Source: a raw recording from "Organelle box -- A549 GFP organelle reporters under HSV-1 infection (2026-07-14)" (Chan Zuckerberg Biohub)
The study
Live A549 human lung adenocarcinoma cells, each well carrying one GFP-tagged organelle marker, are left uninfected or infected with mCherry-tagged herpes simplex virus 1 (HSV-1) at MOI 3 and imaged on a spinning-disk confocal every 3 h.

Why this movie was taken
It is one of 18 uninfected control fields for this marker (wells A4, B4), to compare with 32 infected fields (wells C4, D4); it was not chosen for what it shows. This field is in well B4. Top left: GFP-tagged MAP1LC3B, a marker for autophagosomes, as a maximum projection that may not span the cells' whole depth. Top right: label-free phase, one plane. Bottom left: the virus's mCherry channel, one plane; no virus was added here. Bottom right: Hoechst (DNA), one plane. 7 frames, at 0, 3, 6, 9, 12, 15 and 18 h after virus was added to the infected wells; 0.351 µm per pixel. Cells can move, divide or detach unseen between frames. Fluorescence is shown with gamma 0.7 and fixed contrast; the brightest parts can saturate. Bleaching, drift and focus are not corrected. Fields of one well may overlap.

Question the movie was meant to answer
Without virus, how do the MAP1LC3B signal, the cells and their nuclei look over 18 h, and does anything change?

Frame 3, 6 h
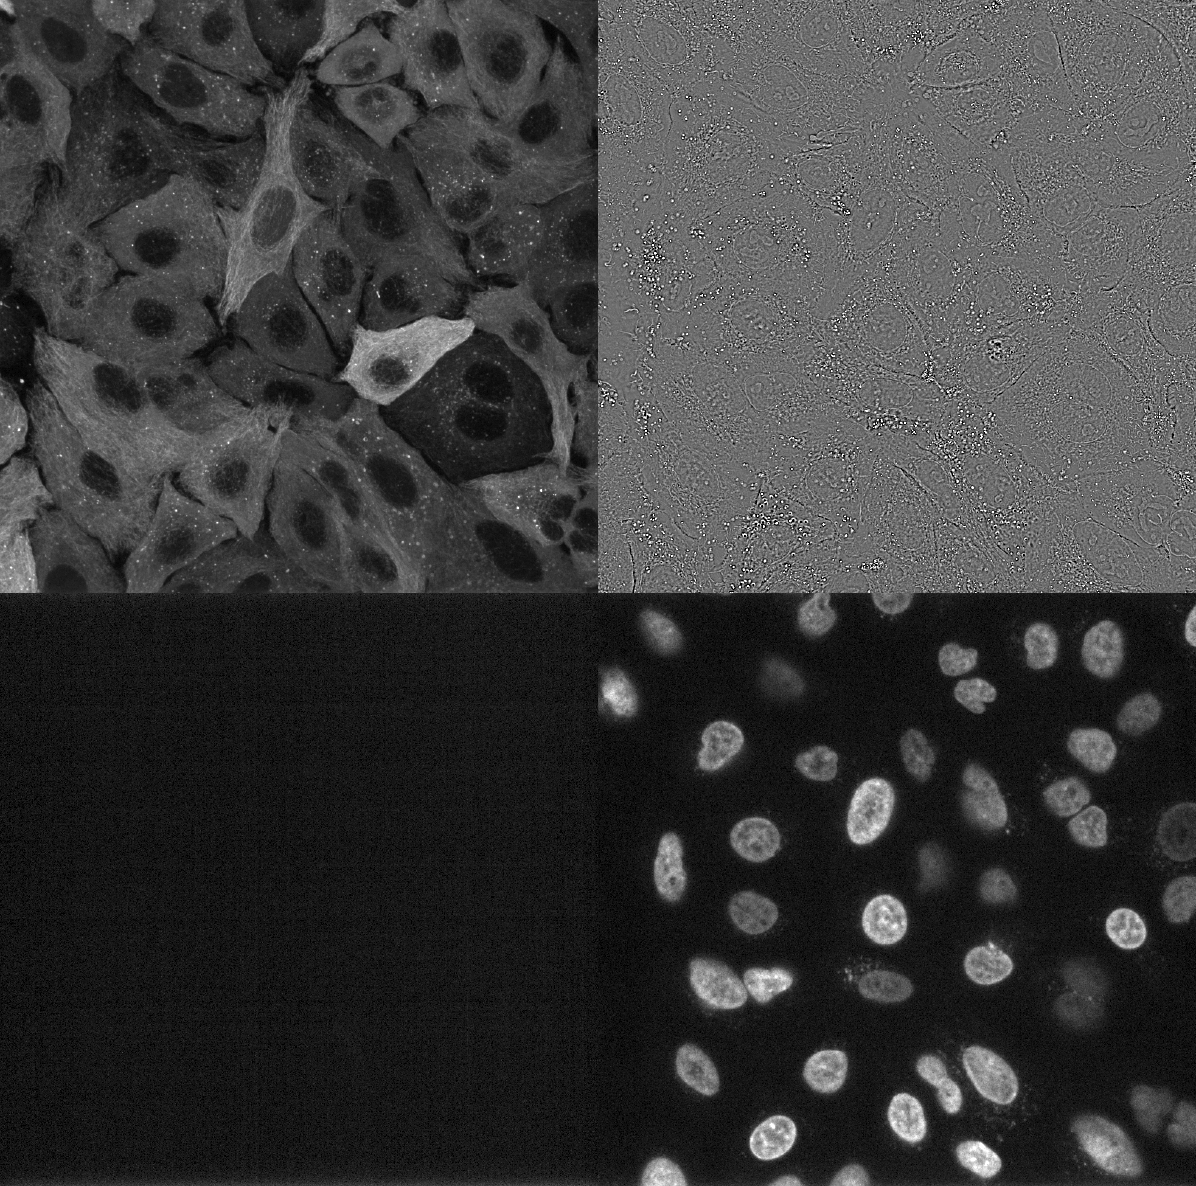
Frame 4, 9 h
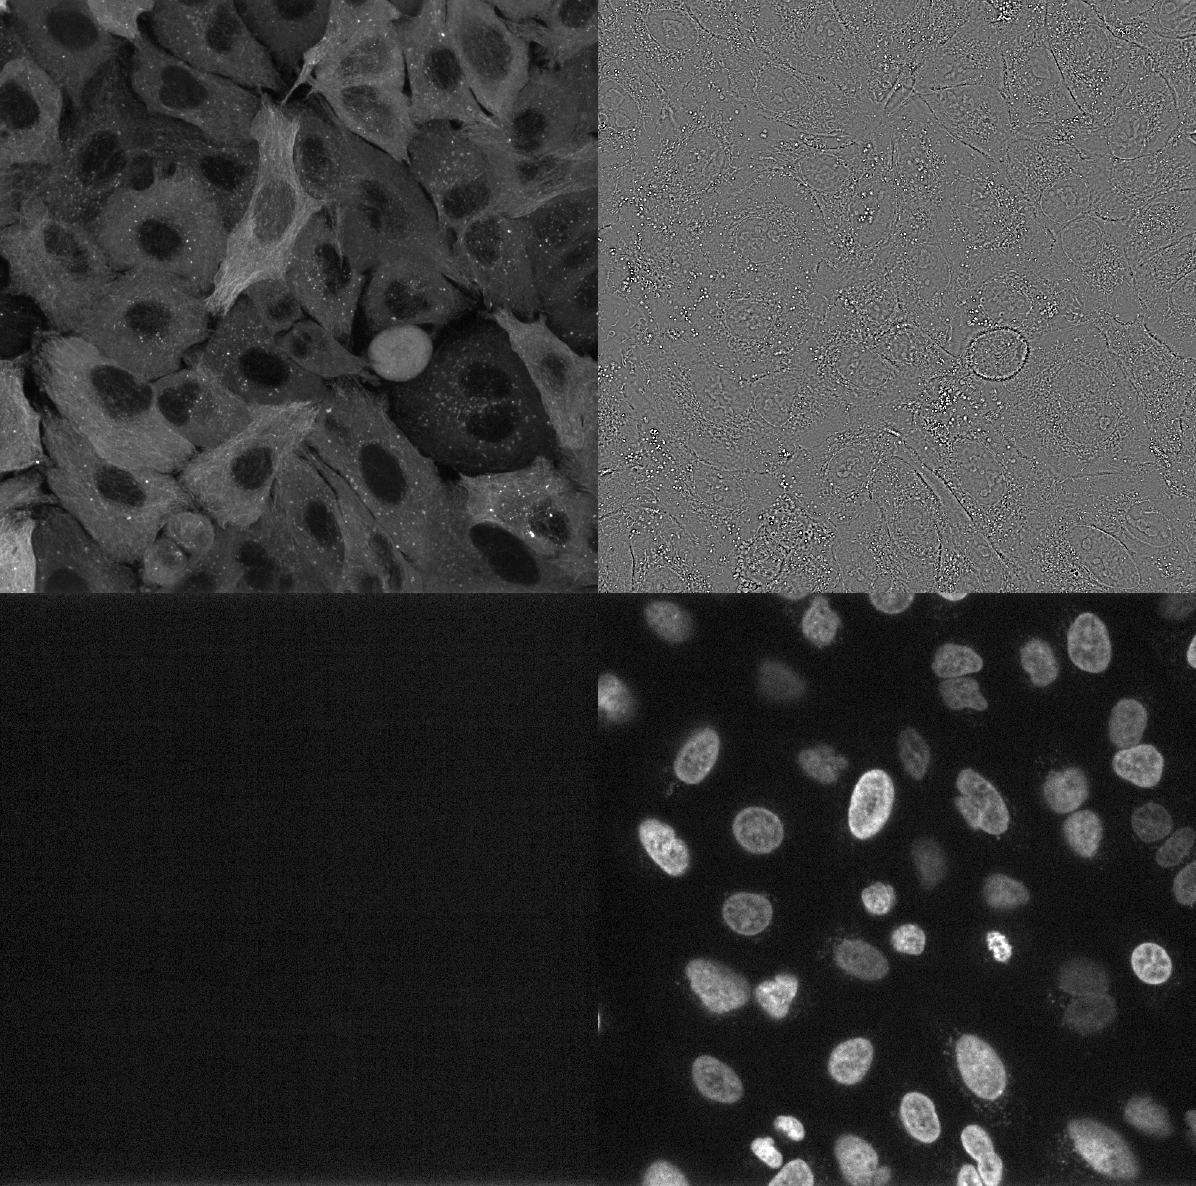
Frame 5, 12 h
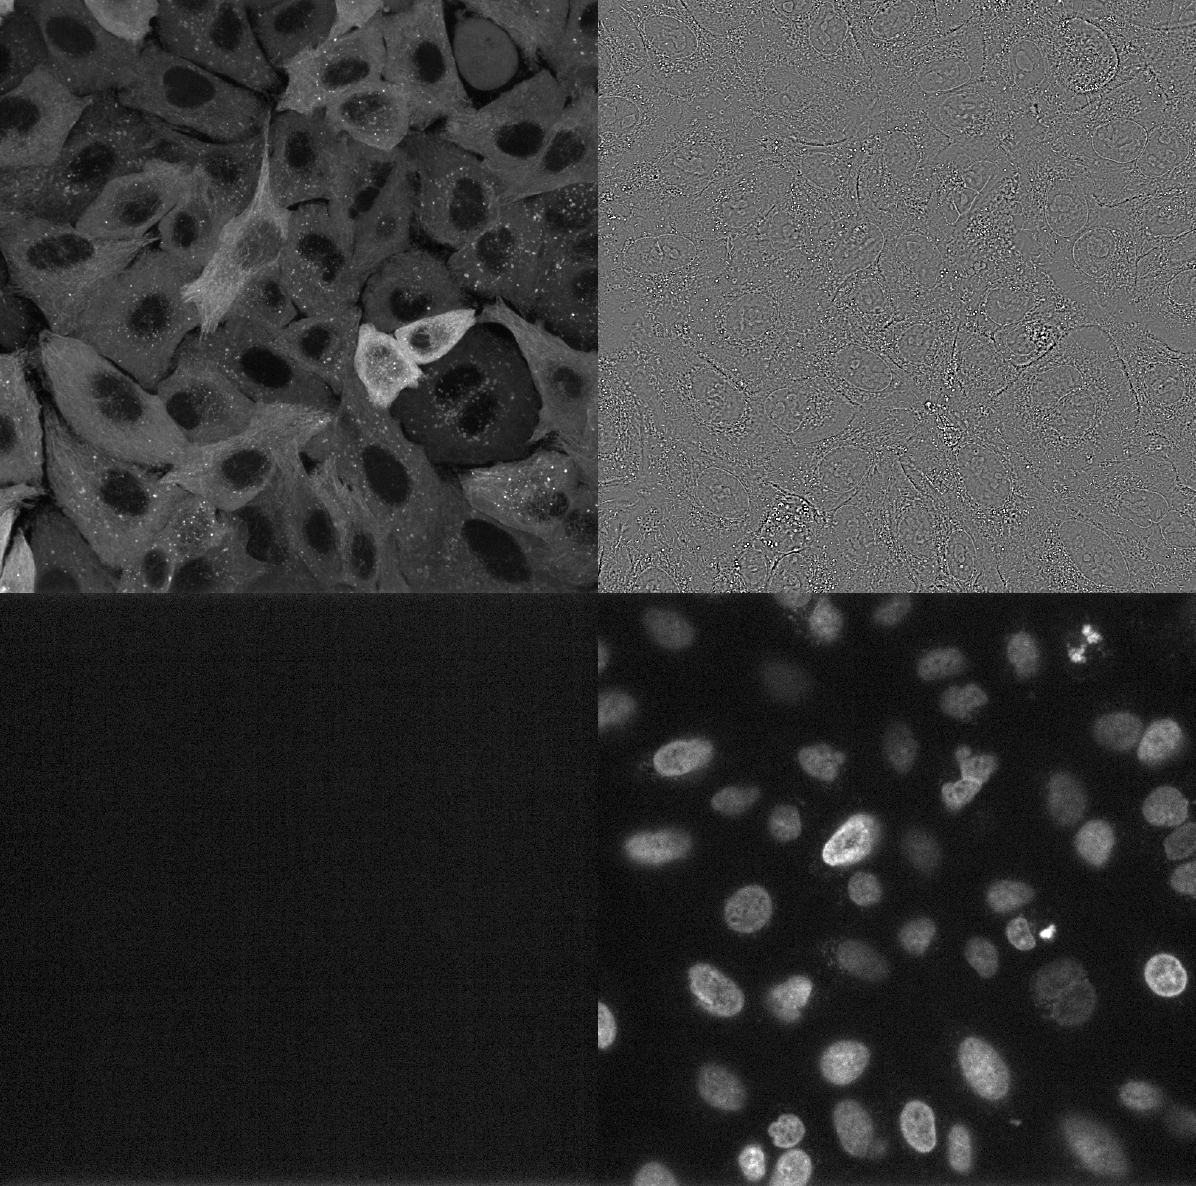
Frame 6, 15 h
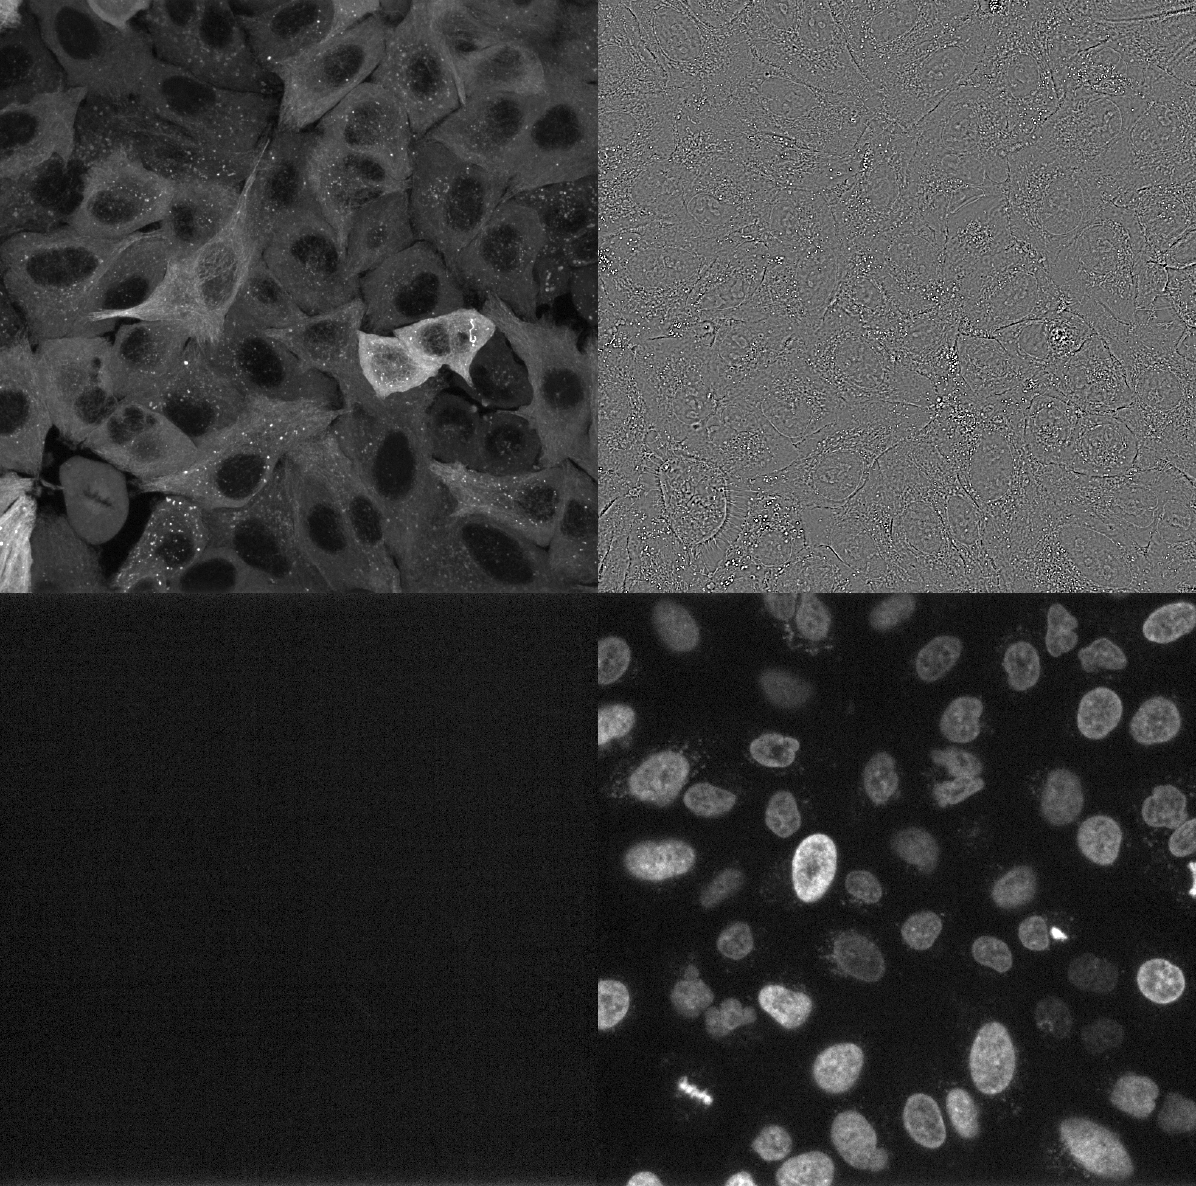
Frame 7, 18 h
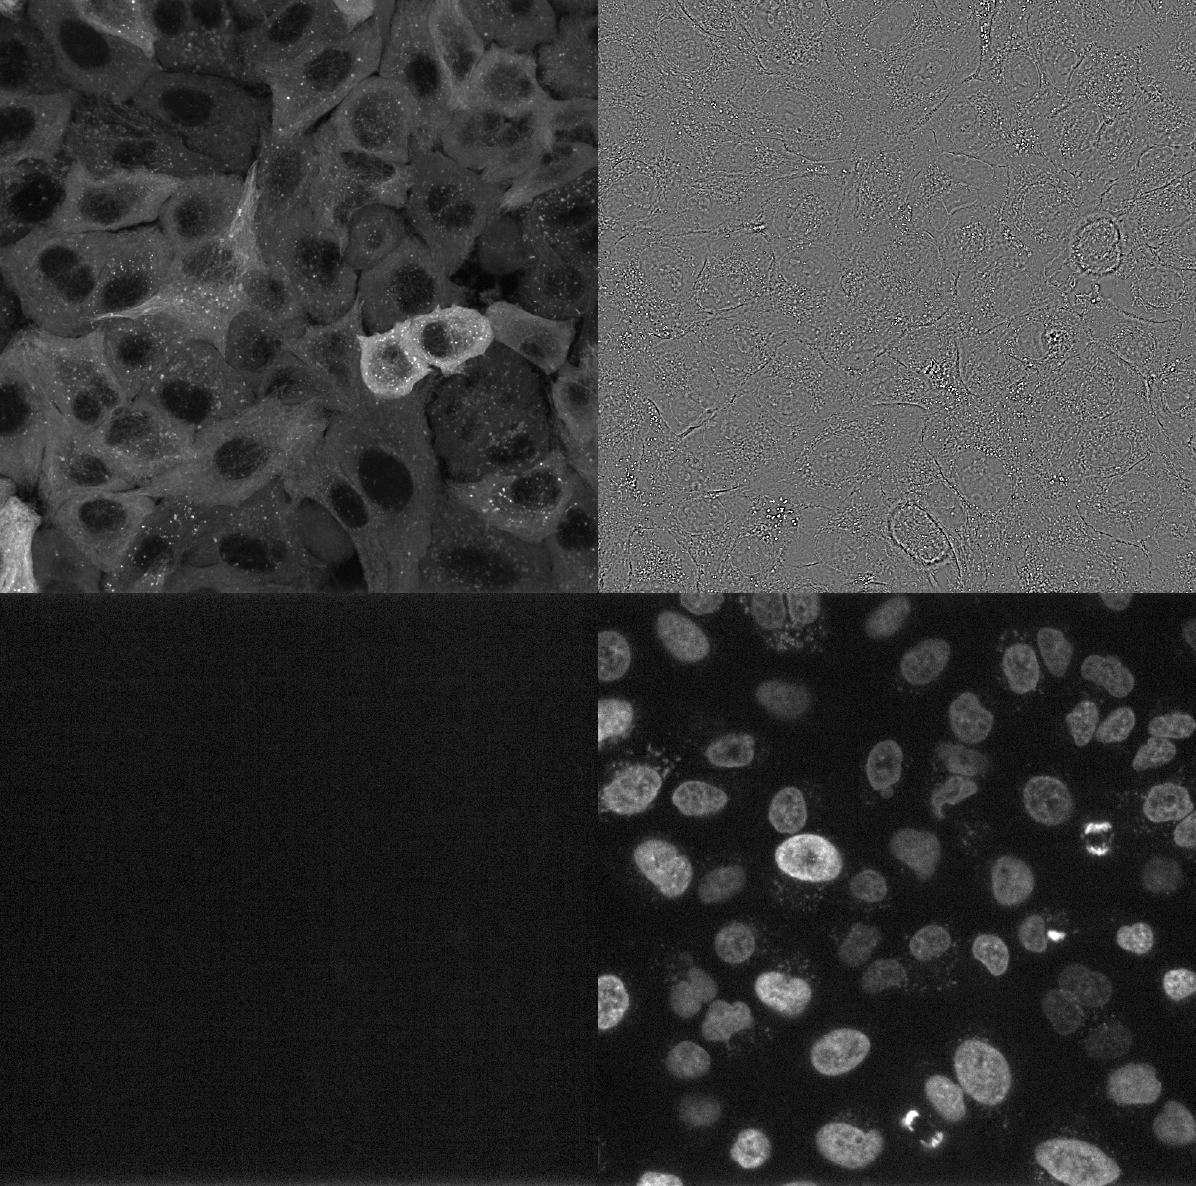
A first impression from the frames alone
Binucleate cell replaced by three dim nuclei, whose cells then seem to share one territory. Seen: one large cell with two touching dim nuclei persists from 0 to 12 h. At 15 h three smaller, separate dim nuclei lie in small cells on the same spot. At 18 h the three nuclei remain, two of them touching, but cell borders are unclear and puncta spread across one broad area. Known: binucleate cells carry extra centrosomes and can divide in a multipolar way. Inference: a tripolar division was followed by failed or regressed cytokinesis, turning a binucleate cell into a trinucleate one. The division itself fell between frames and was not seen. The three nuclei had far fewer puncta around them at 15 h than the mother had, so autophagosome load may have been reset during the division.

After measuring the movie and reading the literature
One two-nucleus cell became three nuclei; re-merging unproven
In one uninfected lung cancer cell, two nuclei were replaced by three within three hours, probably by an unseen three-way division, but the apparent later re-joining of the daughters may only be daughters spreading back against each other.

What could not be tested comes first. Frames are 3 h apart, so no mitosis was seen; Hoechst is one plane; there is no membrane marker. This is one event in one of four uninfected fields looked at, with 0 of 3 other fields showing another.

Cells with two nuclei often carry extra centrosomes and can build three-poled spindles (established knowledge). The reader proposed that one did so and then failed to stay divided.

The images do show the change. A large LC3-dim cell holds two touching, weakly stained nuclei at 0-12 h; three occupy its place at 15 and 18 h. No other nearby nucleus is as dim, so immigration is unlikely. From 12 to 15 h this group lost about a third of its summed Hoechst while neighbours gained. That favours remodelling of all the nuclei, but weakly: from 9 to 12 h the pair had not followed its neighbours' focus change either, and the largest 15 h nucleus matches the smaller mother nucleus in area.

Another field shows how one can be misled. In A_4_2 two touching nuclei become three, then four, because two abutting cells divide in turn. A seam crosses that pair; none is visible across our mother cell, although my numerical score could not separate the two.

At 15 h a dark cleft sets off the top daughter, and LC3-bright dots surround a three-way junction, resembling the facing edges of one fresh sister pair in A_4_2. They may be midbody remnants, but no midbody marker was used. No gap separates the left and low nuclei. I put tripolar division at about 60%, a two-way division with one binucleate daughter at 20%, and division of only one of two abutting cells at 15%.

The rejoining is weaker still. At 18 h no border is resolved between any of three pairs. A maximum projection can hide a membrane where sisters overlap, and one separated pair in A_4_2 lost its cleft within 3 h. Against mere re-spreading, one dim sister pair in A_4_4 kept a dark line at 9, 12 and 18 h. Touching nuclei prove nothing, as those in A_4_2 touch across a membrane.

The puncta claim is overstated as an effect of this division. Summed contrast fell to 55% and recovered, while density fell only from 6.3 to 5.8 per 100 µm2; one ordinary division in A_4_4 behaved alike. Repression of autophagosome synthesis in mitosis is known.

Spontaneous tripolar mitosis with cytokinesis failure is described in MCF10A, and tripolar division of a binucleate cell has been filmed. Nothing is established here as new.

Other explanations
1. Two abutting cells, one dividing (the A_4_2 pattern): about 15%. For: 18 h Hoechst is 255 against 184+113, and the largest nucleus keeps its area. Against: no visible seam; its Hoechst is 0.5-0.7x that of either mother nucleus at 15 h; an LC3 dot also on its side of the cleft.
2. Bipolar division of the binucleate cell, one daughter keeping two nuclei: about 20%. For: no gap between left and low; 186 against 141+85 at 15 h. Against: they lie in separate rounded lobes in GFP and phase.
3. Other, including a four-way division with a hidden nucleus or neighbours moving in: about 5%. The GFP projection shows three nuclear shadows at 15 h.
4. Merging at 18 h is only re-spreading: about 60%. For: in A_4_2 the cleft between separate sisters closes within 3 h to a short slit (one pair), and the bright sisters of this field show a ridge, not a dip, where they touch. Against: one dim A_4_4 sister pair keeps a dip (0.59, 0.53, 0.71 at 9, 12, 18 h), so borders can stay visible.
5. Special resetting of puncta: not supported. One ordinary two-way division in A_4_4 gives the same dip (bright puncta 28, 10, 37).

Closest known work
Nearest: PMC13325660 (opened, passages): spontaneous tripolar mitosis in about 1-2% of MCF10A divisions, with cytokinesis failure during or after it giving polyploid cells, citing live imaging (Figure S8a,b, not viewable here). Same: unprovoked, three-way, then failed cytokinesis. Differs: cell line, no LC3, direct evidence of the mitosis.
PMC5355243 (opened, passages): a filmed binucleated bronchial epithelial cell divides tripolarly into three daughters; daughters fusing into bi- or multinucleated cells also described. Differs: asbestos study, FISH readout.
PMC6721694 (opened, passages): cells made polyploid by cytokinesis failure or fusion divide multipolarly more often than bipolarly after heat stress.
PMC2289843 (opened, passages): tripolar poles receive 18-46% of the DNA; the shares here, about 45, 34, 21% in one plane at 15 h, do not conflict but are no DNA measurement.
PMC7138195 (opened, whole): autophagosome synthesis is repressed in mitosis and resumes after; advises against LC3 puncta as the readout.
PMC6199859 (not opened, abstract): polyploid multinucleate A549 cells after staurosporine.
Left as new: nothing established; at most an LC3 view of one untreated A549 example.

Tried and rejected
Seam ridge statistic: mother cell 1.11-1.37, abutting A_4_2 pair 1.12-1.32, so it fails to find the known case; only the straightened pictures differ. DNA accounting: rejected, since non-dividing nuclei vary up to 2x with focus and the pair does not follow its neighbours from 9 to 12 h. Gap test on equally bright touching sisters: unreliable. Puncta in fixed circles replaced by hand-drawn outlines, which have no repeat-drawing error estimate. First watershed merged the pair at 6-12 h.
Could processing have produced it? The change from two to three nuclei: unlikely, since Hoechst, GFP shadows and phase agree. The missing border at 18 h: yes, a maximum projection can hide a membrane where sisters overlap. The nuclear dimming: partly, through the single Hoechst plane.

